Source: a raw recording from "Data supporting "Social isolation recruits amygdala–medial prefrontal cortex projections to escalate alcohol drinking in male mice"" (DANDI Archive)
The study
The authors image neurons of the basolateral amygdala (BLA) or medial prefrontal cortex in male mice with a head-mounted miniscope, before or during social isolation, and ask how isolation and the BLA-prefrontal pathway affect alcohol drinking and neural responses to alcohol and social contact.

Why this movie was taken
It is one of many recordings made before and after isolation, with and without stimulation, so that conditions can be compared; it was not chosen for its content. Freely moving C57BL/6J male M1-1, after 14 days of isolation, is in its home cage with an unfamiliar juvenile, added roughly 40 s before the clip and present throughout. Prelimbic neurons express GCaMP7f (brighter when active), imaged one-photon through a GRIN lens. BLA axon terminals there express Chrimson; the clip lies within the 5-min period of 20 Hz red-light stimulation (590-650 nm, 1 mW/mm2). Left: background-filtered fluorescence, fixed contrast. Right: each pixel minus its 25th percentile in this clip; a difference, not dF/F. 200 frames, 0-59.7 s, about 0.3 s apart, each averaging 3 raw frames. No motion or bleaching correction by the clip makers; scale unknown. Social contacts are not timed, and no pre-juvenile or pre-stimulation baseline is included.

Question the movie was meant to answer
Does prelimbic activity change over this minute, in which places and when, and is any change distinguishable from image motion?

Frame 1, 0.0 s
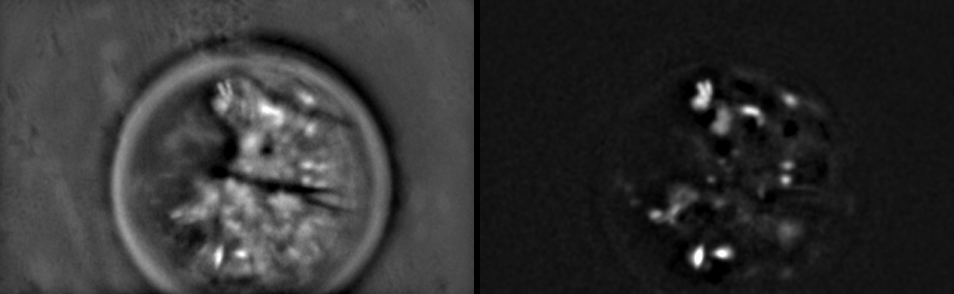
Prelimbic cortex is already under two drives as the clip opens: an unfamiliar juvenile has been in the cage for about 40 s, and red light is pulsing Chrimson-bearing BLA terminals at 20 Hz. From other work, BLA axons release glutamate onto prelimbic pyramidal cells and also onto interneurons, whose GABA can cancel or outweigh the excitation, so individual cells could rise, fall or stay unchanged. When a neuron fires a burst, calcium enters and GCaMP7f brightens within a fraction of a second, then fades over a second or so; at 0.3 s per frame, the movie follows bursts, not spikes.

Beneath the GRIN lens, labelled tissue fills most of the view except one dim flank, and blood vessels cross it as dark branches because haemoglobin absorbs the light. Several compact spots, probably somata or clusters of them, stand above their own low level: a pair at the lower margin, a group at the upper edge, and two neighbours beside the central vessel. They are probably cells with raised calcium. Some, such as the arc near the top, abut dark patches, which a small tissue shift or the background filter's surround could produce. One frame cannot separate these, and without a baseline neither drive can be credited.

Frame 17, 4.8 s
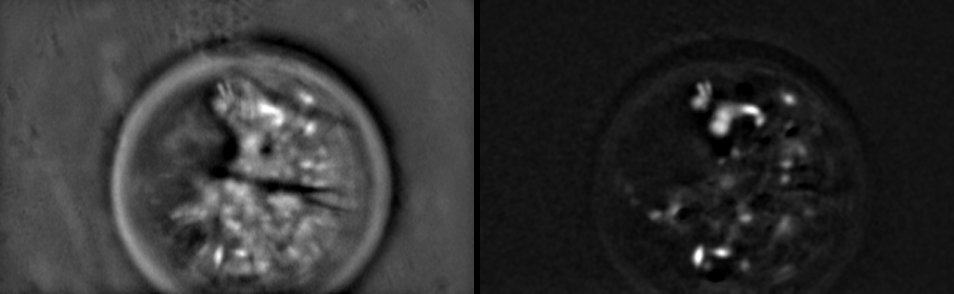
Prelimbic neurons are changing activity locally and in different directions. Between 1.5 and 3.3 s, calcium rises in the arc near the top and in the dimmer patch beside it, until they form one continuous band that is still bright at 4.8 s. A climb held this long suggests sustained or repeated firing, probably by several adjacent cells and their processes, since single GCaMP7f transients would already be fading.

Meanwhile the forked group at the upper edge dims gradually. Of the two neighbours beside the central vessel, one flares at 1.5 s and then fades while the other declines, so they behave as separate cells.

Vessels hold their place through the arc's rise, and a shift would not brighten it while dimming its neighbours, so activity is the better reading. At 4.8 s, the lens rim leaves a ghost and the lower pair gains a dark edge, indicating slight motion; faint new spots there are uncertain. With 20 Hz drive ongoing, these staggered changes do not reveal their trigger.

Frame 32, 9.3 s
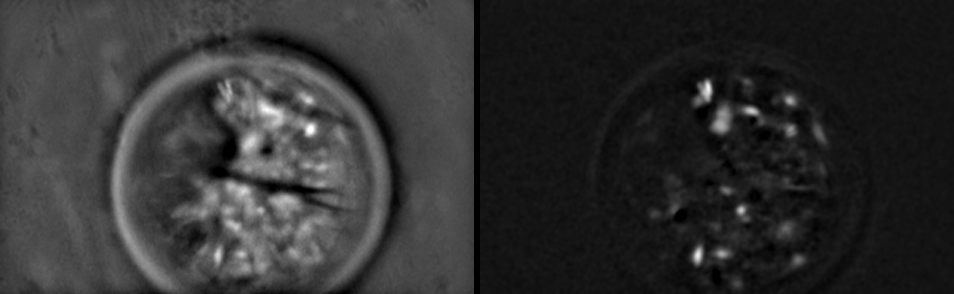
Activity in prelimbic cortex is passing between small groups of cells rather than rising across the field. The arc near the top stays bright to about 6.3 s, then loses calcium gradually through 9.3 s, while the adjoining patch falls more slowly. Their different decay suggests separate cells or processes whose firing is tapering, since GCaMP7f alone would clear faster.

As the arc declines, a cell beside its far end, below its own level at 4.8 s, starts to brighten at 6.3 s, peaks near 8.4 s and weakens by 9.3 s. A spot at the central vessel flares at 7.2 s and then fades; just below, one of two close neighbours rises while the other dims. These compact, staggered transients fit separate bursts better than a common shift.

One prong of the forked group fires a new burst, climbing from 7.5 s to about three times its earlier excess by 8.7 s, while its other lobes keep dimming. A displacement too small to move a cell by a tenth of its width could not produce that. A softer streak near the lens edge grows slowly and is harder to read.

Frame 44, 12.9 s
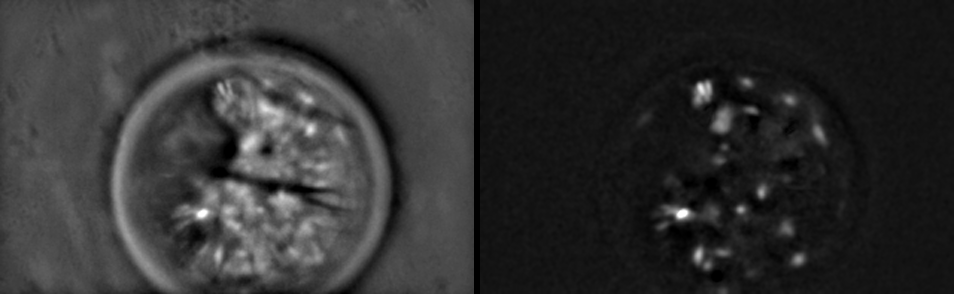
A neuron, or a tight cluster, beside the dim flank below the central vessel begins the strongest calcium rise so far. A faint, diffuse glow spreads there by 11.1 s, a compact core appears at 11.7 s, and it climbs steeply through 12.9 s, as repeated firing would produce. Streaks fanning from the core may be its dendrites or neighbouring neuropil, though nearby vessel shadows could also carve that pattern.

Elsewhere, the handover between cells continues. The cell beyond the arc's far end loses its calcium by 11.1 s. Two small spots below the adjoining patch brighten from 9.9 s and then weaken, the upper one more clearly, while another beneath the central vessel rises from 10.2-10.5 s and stays up.

In the forked group, a second prong roughly doubles its excess calcium between 11.1 and 12.9 s while the prong that fired first begins to decay, so the fork holds at least two separately driven cells or processes.

Stripes along the vessel come and go with the rim ghost, marking motion, but the new core persists at 12.9 s when both are faint. Under continuing 20 Hz drive, such scattered onsets suggest local network state or behaviour also shapes firing, but the trigger is unknown.

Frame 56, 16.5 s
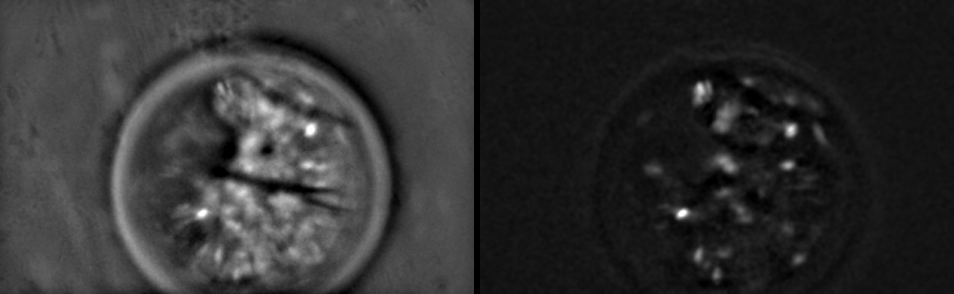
Two prelimbic cells, or tight clusters, across the field from the strong core fire in near unison, and both have fired before: the upper is the cell beyond the arc's far end that peaked at 8.4 s, the lower the neighbour beside the vessel that flared at 1.5 s. Both gain calcium from about 14.1 to 14.7 s and are bright by 15.3 s. The lower then declines while the upper stays high at 16.5 s. Their close onsets may reflect shared input, brief local recruitment or coincidence; their different decays suggest separate cells. Both stand out at 14.7 s, when the rim ghost is weak, so motion is a poor explanation.

The strong core stays bright to about 15.3 s, then weakens, probably as its burst tapers. Its surrounding streaks lose signal too, but remain faintly visible, so they are partly standing structure. The forked group's second prong peaks near 14.4 s and then declines slowly. The patch beside the arc brightens again, then eases, while the spot beneath the central vessel fades.

A two-lobed spot above the vessel strengthens from 15.6 s and a faint one in the dim flank from 15.9 s; both are compact local rises, though darkened vessel edges and the returning ghost leave them less certain.

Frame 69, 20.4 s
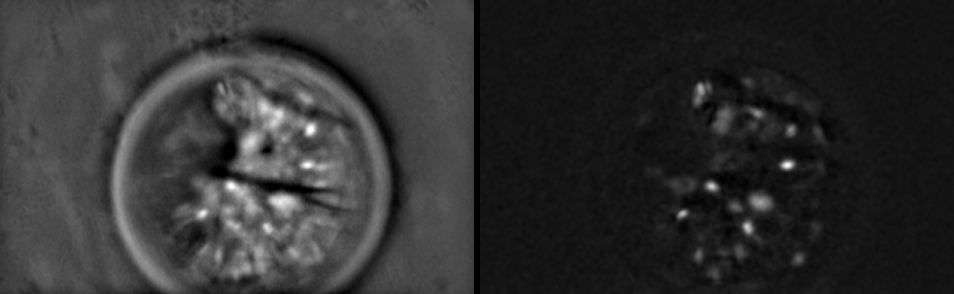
Active cells keep replacing one another, and the pair that fired almost together now separates. The lower cell launches another calcium rise from 17.4 s, peaks near 18.0-18.3 s and then decays, while its upper partner fades steadily from about 17.7 s. Any shared input at 15 s therefore did not keep them coupled; each probably follows its own mix of excitation and inhibition.

A compact cell on the lower side of the central vessel rises from 17.4 s too and is bright by 18.6 s, as the two-lobed spot above the vessel loses calcium. That spot stayed up through steadier frames before fading, so activity now looks likelier than motion. The strong core keeps tapering.

By 19.8 s, a broad patch below the vessel and a compact cell beneath it begin rising, and both climb by 20.4 s. The patch's soft outline suggests a deeper cell or neuropil. The ghost and vessel stripes at 19.2 s mark motion, but these new rises continue after they weaken. Steady 20 Hz drive alone does not explain this staggering.

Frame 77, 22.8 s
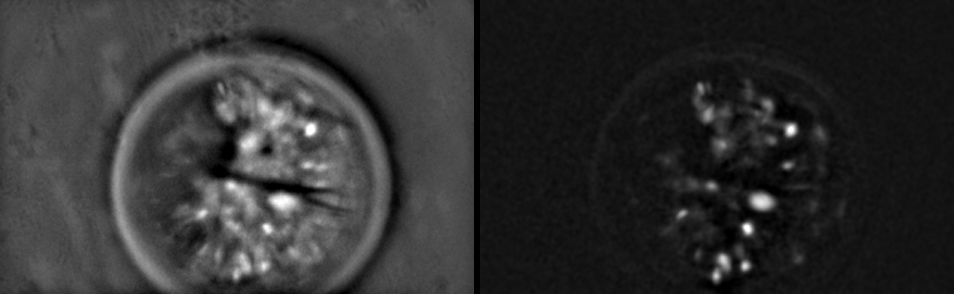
The split pair now swaps roles. The upper cell starts its third burst of the clip by 20.7 s, is bright by 21.3 s and stays up, while its lower partner loses calcium steadily. So few alternations cannot show mutual inhibition; independently timed bursts fit as well.

Below the vessel, the broad patch climbs through 22.8 s, whereas the compact cell beneath it peaks near 21.6-21.9 s and then eases, so they probably receive separate drive. As it brightens, the patch becomes a well-bounded oval, making a slightly defocused cell or tight cluster likelier than neuropil. The cell on the vessel's lower side fades.

Near the lower margin, a group of compact cells joins in sequence: one rises from 21.0 s, and a neighbour is clear by 22.5 s. In the upper group a cell below the fork climbs from 21.3 s, and a small cell beside the bright upper one flares at 21.9-22.2 s and decays. A softer glow above the vessel also grows from 22.2 s. The rim ghost returns at 22.8 s, but the tissue itself hardly shifts, so these compact gains are better read as activity.

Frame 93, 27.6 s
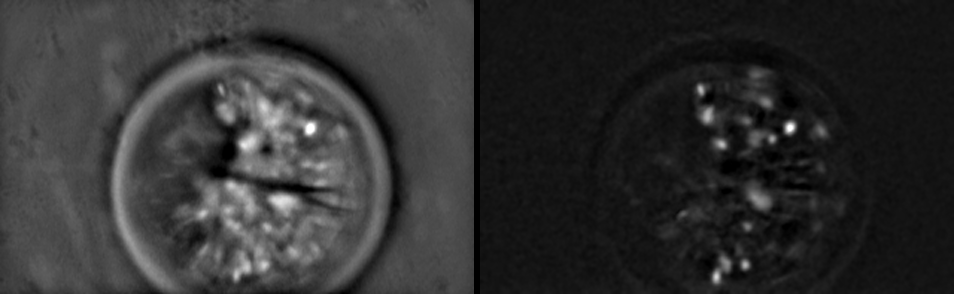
Activity below the central vessel winds down while cells between the vessel and the upper edge take over, again without a field-wide rise. The oval holds to about 24.3 s and then loses calcium slowly, whereas the compact cell beneath it has been declining smoothly since its 21.9 s peak, halving by about 24.3 s and faint by 27 s. The oval's longer decline probably reflects tapering firing rather than indicator decay alone.

The bright upper cell stays active apart from a dip at 24.6-25.5 s. The small neighbour that flared at 22 s fires again as that dip occurs, peaks around 25.2-26.1 s and has lost about half its excess by 27.6 s; a common shift would not give these separate time courses. A softer cell toward the lens edge also gains calcium by 24.3 s. The cell below the fork stays up throughout. The glow above the vessel becomes compact and persists when the rim ghost is weak, so its earlier rise now looks like activity.

Near the lower margin, one cell peaks at about 23.7 s and its neighbour, firing again, at 25.5 s, so the group is not one unit. Dark patches deepen beside the vessel from 25.2 s, and stripes return by 27.6 s; motion, focus or blood-volume change could contribute, so signals there are least secure.

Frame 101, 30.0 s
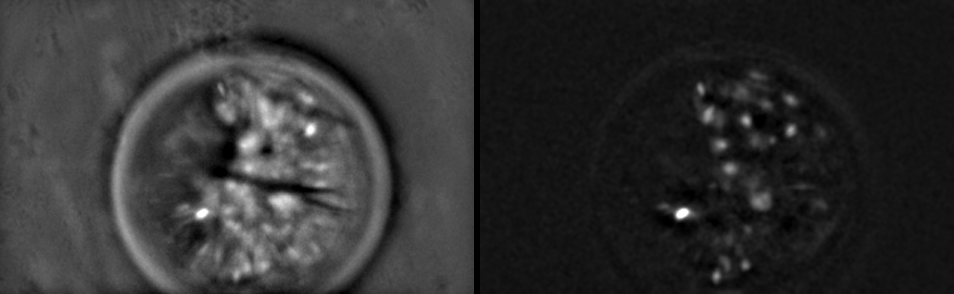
The strong neuron, or tight cluster, beside the dim flank fires again about 16 s after its first burst began, at the same site and with the same fan of streaks. A thin glow at 27.6-27.9 s becomes an intense compact core by 28.5 s and stays up through 30.0 s. The steep climb and hold suggest repeated firing rather than one brief transient. Dark flanks beside the core probably come from the background filter, so they are not evidence of inhibited neighbours.

Between the vessel and the upper edge, the bright cell loses calcium gradually after 28 s, while a smaller cell beyond it appears by 28.5 s and is clear by 29.7 s. A cell nearer the middle rises by 27.9-28.5 s and holds. Beside the central vessel, another emerges faintly at 29.1 s and strengthens through 30.0 s.

Motion stripes return at 29.1 s and weaken afterwards, yet these gains persist, favouring local activity. Between its two bursts the core's calcium drained slowly, with a small shoulder near 22 s, and was still slightly raised when it fired again. Strong firing is therefore episodic under continuing stimulation, which suggests additional gating, its source unknown.

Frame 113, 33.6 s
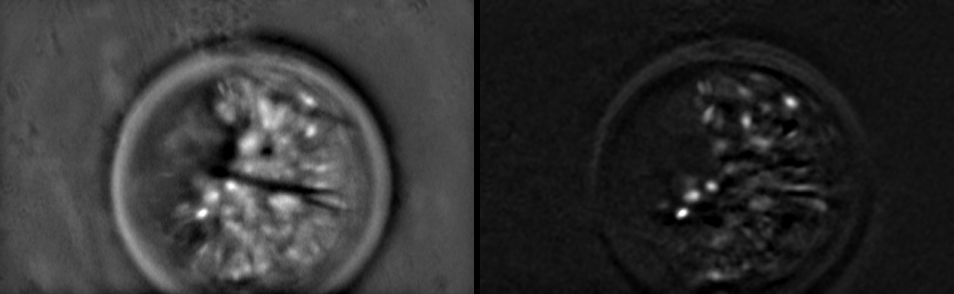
Two more cells, or tight clusters, join the strong core beside the dim flank, forming a short active row toward the central vessel. The nearest gains calcium faintly by 31.8 s; the next, the vessel-side cell that fired at 18-19 s, is clear by 32.4 s, and both are bright by 33.0 s and still up at 33.6 s. The core stays intense to about 31.8 s, then eases. This order could reflect local recruitment or shared input arriving at different strengths; one sequence cannot show that activity spread from the core, and the far cell's earlier burst without the near one shows they can fire apart.

Elsewhere, the cell beside the central vessel peaks near 30.6 s and fades. Toward the upper edge, the bright cell loses nearly all its excess calcium by 32.4 s. A neighbour nearer the edge strengthens gradually from 28 s, but its further jump at 32.7 s coincides with the tissue shift and may not be calcium.

The rim ghost and vessel stripes surge from 32.7 s, making much of the texture around the vessel motion. Both row cells appeared while the ghost was weak, so activity better explains their onset. A tapered streak at the vessel's far end also rose before the shift, but could be a process or vessel edge.

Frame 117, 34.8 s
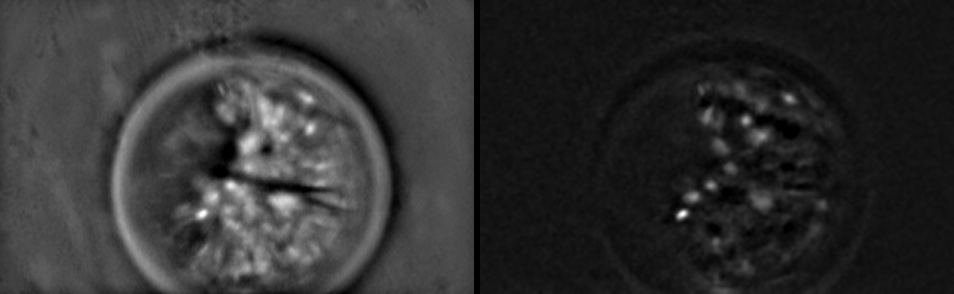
The active row beside the dim flank outlasts the tissue movement, confirming sustained calcium in separate cells: all three spots remain at 34.5 s, when the rim ghost and vessel stripes nearly vanish. The core changes little by 34.8 s, while its two neighbours lose about a third of their excess, so their firing probably tapers rather than stopping together.

Between the vessel and the upper edge, activity shifts again. The compact cell nearer the middle loses calcium slowly, while softer neighbours gain it. The bright spot near the lens edge instead drops abruptly between 34.2 and 34.5 s, exactly as the tissue returns, so that fall is probably displacement. A neighbour nearer the dim flank strengthens by 34.2 s, before the ghost clears, favouring activity. A second rounds up below the compact cell, and a third sharpens beside the vessel at 34.5 s; settling tissue may contribute to both. The oval below the vessel also brightens modestly, perhaps a renewed burst.

A dark band across the upper group persists at 34.5 s and includes the site of the bright upper cell, which is now below its own usual level. Focus change, vessel filling or reduced neuropil activity could contribute elsewhere along it; it does not establish inhibition.

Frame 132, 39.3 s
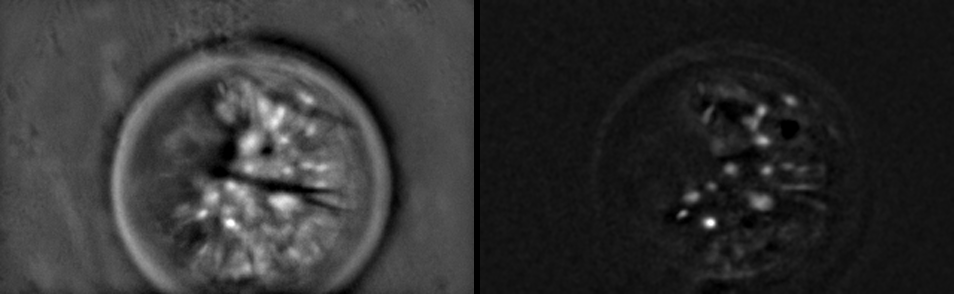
Prelimbic activity leaves the strong core and moves to its neighbours, so the active row beside the dim flank holds separately driven cells. The core loses calcium steadily, while the adjacent cell dips by 36.3 s, flares again at 36.6-37.2 s and then eases. Just below the row, a previously quiet cell appears by 37.8 s and climbs to become the brightest spot at 39.3 s, probably through repeated firing.

The cell beside the vessel, whose sharpening might have been settling tissue, peaks near 36.3 s and declines over seconds, so it now looks active. The oval also strengthens to 36.3 s; a lobe then extends from it and recedes by 39.3 s, suggesting a second, adjoining cell.

In the upper group, the dark band contracts to a round patch that persists at 37.2 s, when the rim ghost is weak. It sits on the bright upper cell that fired at 8, 15 and 21-29 s and has its outline, so the cell has probably fallen quiet, leaving it below its own usual calcium level. Lost firing need not mean inhibition. Streaks at the vessel's far end return by 39.3 s and probably reflect motion.

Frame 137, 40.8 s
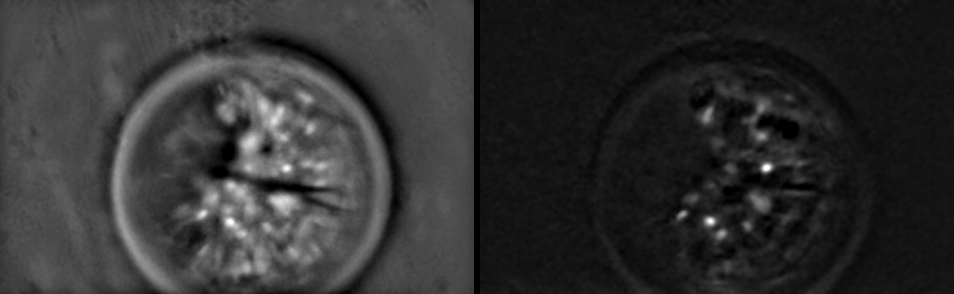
A cell just above the central vessel fires a fresh burst while its nearest neighbour along the vessel fades. Its calcium, already climbing at 39.3 s, peaks near 39.9-40.5 s and has lost about a quarter by 40.8 s, when it is still among the brightest spots. A rise over about a second with a brief plateau suggests a rapid run of spikes. The rim ghost nearly vanishes at 40.5 s without dimming the cell, so activity explains it better than motion.

The recently recruited cell below the row eases slightly, probably as its firing tapers. A neighbour just beneath it gains calcium from about 40.2-40.5 s, before the tissue moves; another, farther along, is clear only at 40.8 s and is less secure. Proximity may reflect shared input, but does not show spread.

The vessel streaks weaken at 40.5 s, supporting motion as their cause. The round dark patch over the silent upper cell stays put until then, but its elongation at 40.8 s coincides with renewed displacement and should not be read as lost firing.

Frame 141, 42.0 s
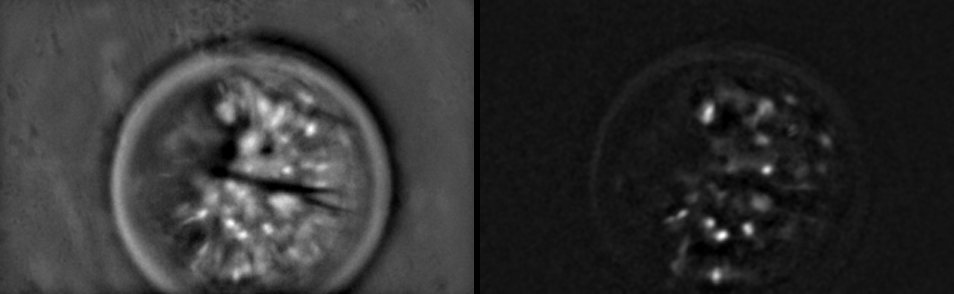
Prelimbic activity spreads across more cells below the row while an earlier burst tapers. The cell just beneath the recently recruited one keeps gaining calcium and overtakes it by about 41.7 s. The farther neighbour, insecure at 40.8 s, is bright at 41.4 s when the rim ghost and vessel streaks nearly vanish, so it now looks active; it is the compact cell that fired at 20-24 s. The recruited cell and the one above the vessel ease slowly, probably as firing tapers. Near the lower margin, a compact cell also fires again from 41.1 s and holds.

In the upper group, the cell below the fork, raised since 21 s, bursts again: its calcium climbs from 40.5 s and roughly doubles by 42.0 s. Nearby, the elongated dark region shrinks to a round patch by 41.4 s, supporting motion as the cause of its extension. The patch then fills in by 42.0 s as the silent upper cell regains calcium step by step from 41.1 s; its recovery does not show that it had been inhibited. The ghost returns only during the last step.

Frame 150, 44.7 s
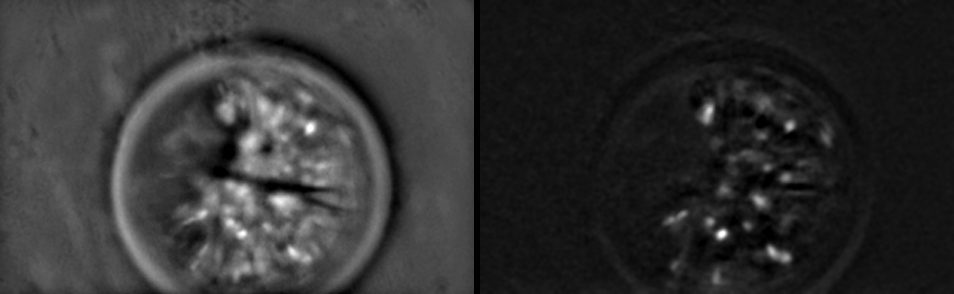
Prelimbic activity leaves the cells below the row and turns up in others on both sides of the vessel, still without a field-wide rise. The cell that overtook its recruited neighbour stays among the brightest throughout, probably through repeated firing, while the recruited cell, the farther neighbour and the compact cell at the lower margin lose calcium. The cell above the vessel also decays over about two seconds; a nearby one flares at 42.6 s and fades by 43.8 s.

Toward the lens edge, the upper cell that had gone dark carries on from recovery into a burst and peaks near 43.8 s, the same cell falling silent and firing again within a few seconds. Beneath the vessel, one cell gains calcium by 42.9 s as the oval brightens and tightens; another beside the vessel, one of the two neighbours active at the start, is clear by 43.8 s. Toward the lower margin, a two-lobed spot, probably adjoining cells, appears at 43.8 s and climbs.

These gains are present at 43.8-44.4 s, when ghost and stripes are weak, favouring activity. Dark pockets at 44.7 s accompany renewed motion and do not show silencing. The staggered timing again argues against 20 Hz drive alone setting it.

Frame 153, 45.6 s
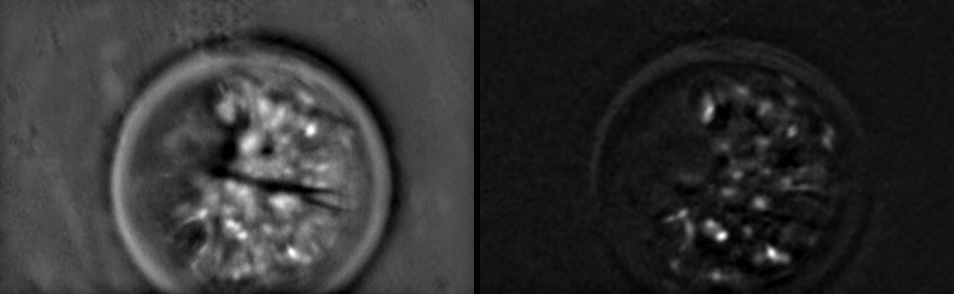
Most prelimbic cells change little over this short stretch, while a few continue the local turnover. Below the row beside the dim flank, the recruited cell, which had been fading, gains a little calcium at about 45.0 s and holds, while its much brighter neighbour loses roughly a fifth of its excess by 45.6 s. The two courses draw closer without meeting, which fits separate firing, though the gain is too small to establish a new burst. Just above the central vessel, a small cell climbs from barely visible through 45.0 and 45.3 s and holds, as the soft band beside it loses signal. The two-lobed spot near the lower margin also strengthens, mainly in its middle, probably through continued firing.

The gain above the vessel is present at 45.3 s and outlasts the ghost's reversal, favouring activity. At 45.6 s the ghost reverses from dark to bright and the upper group's dark pockets rearrange, so those pockets, the sharper spots there and part of the dimming toward the lens edge may be displacement. A thin curved streak beside the dim flank clears progressively; it could be a process or a shifted vessel edge.

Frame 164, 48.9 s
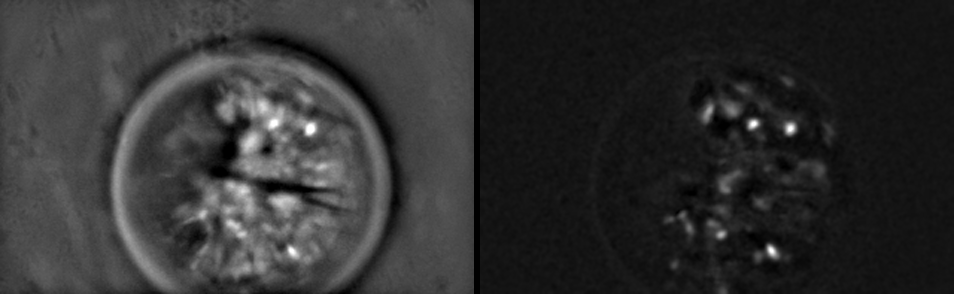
Two prelimbic cells between the vessel and the upper edge fire almost together as the cells below the vessel wind down. The one nearer the middle gains calcium from about 46.5 s. Its outer partner is the bright upper cell, which had been fading since 44 s and turns upward again at about 46.8-47.1 s. Both are clear at 47.4 s; the inner one peaks near 48.0 s and then eases slightly while the outer one is still climbing at 48.9 s. Rises over 1.5-2 s suggest repeated firing, and the near-common onset suggests shared input, though coincidence remains possible. Both hold steady as the rim ghost strengthens at 47.7-48.3 s and nearly vanishes at 48.9 s, so motion is a poor explanation.

Below the row, the recruited cell and its neighbour lose calcium slowly, as does the oval; the small cell above the vessel fades by 47.7 s. The two-lobed spot near the lower margin stays bright longer.

At 48.3 s a compact spot appears by the vessel, broadening into a curved band by 48.9 s, and a softer cell grows in the upper group. Both persist as the ghost fades, favouring activity. The vessel streaks instead come and go with it.

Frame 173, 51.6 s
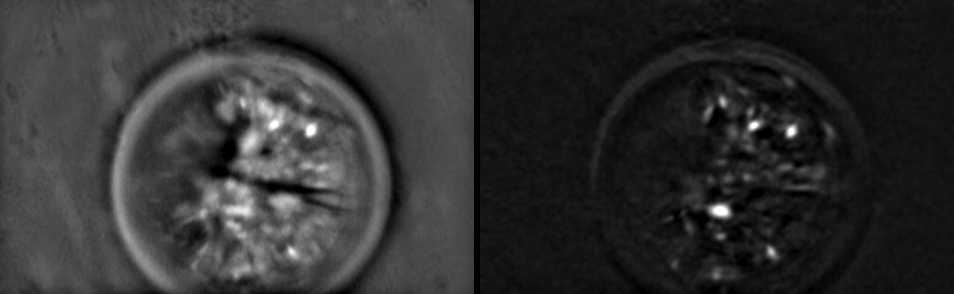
A cell, or tight cluster, below the central vessel and just above the recruited cell fires one of the clip's stronger bursts. Its calcium is a faint, soft patch at 48.9 s, firms up by 49.8 s, climbs fastest between 49.8 and 51.3 s and is at its highest at 51.6 s. That two-second build suggests sustained or accelerating firing. The rise is well under way at 49.8-50.7 s, when the rim ghost is faint, so motion does not explain it; the recruited cell beneath fades meanwhile, so the two are driven separately.

The curved band by the vessel peaks near 50.1 s, then breaks into weak spots as calcium falls, probably in several cells or processes. Toward the upper edge, the near-synchronous pair stays active, its outer member dipping around 50.4 s. A small neighbour, at the site of the arc seen at the start, and a softer cell join the inner one at 49.8 s and weaken by 51.6 s.

The ghost and vessel streaks surge at 51.6 s, making the pair's late sharpening and the surrounding dark pockets insecure.

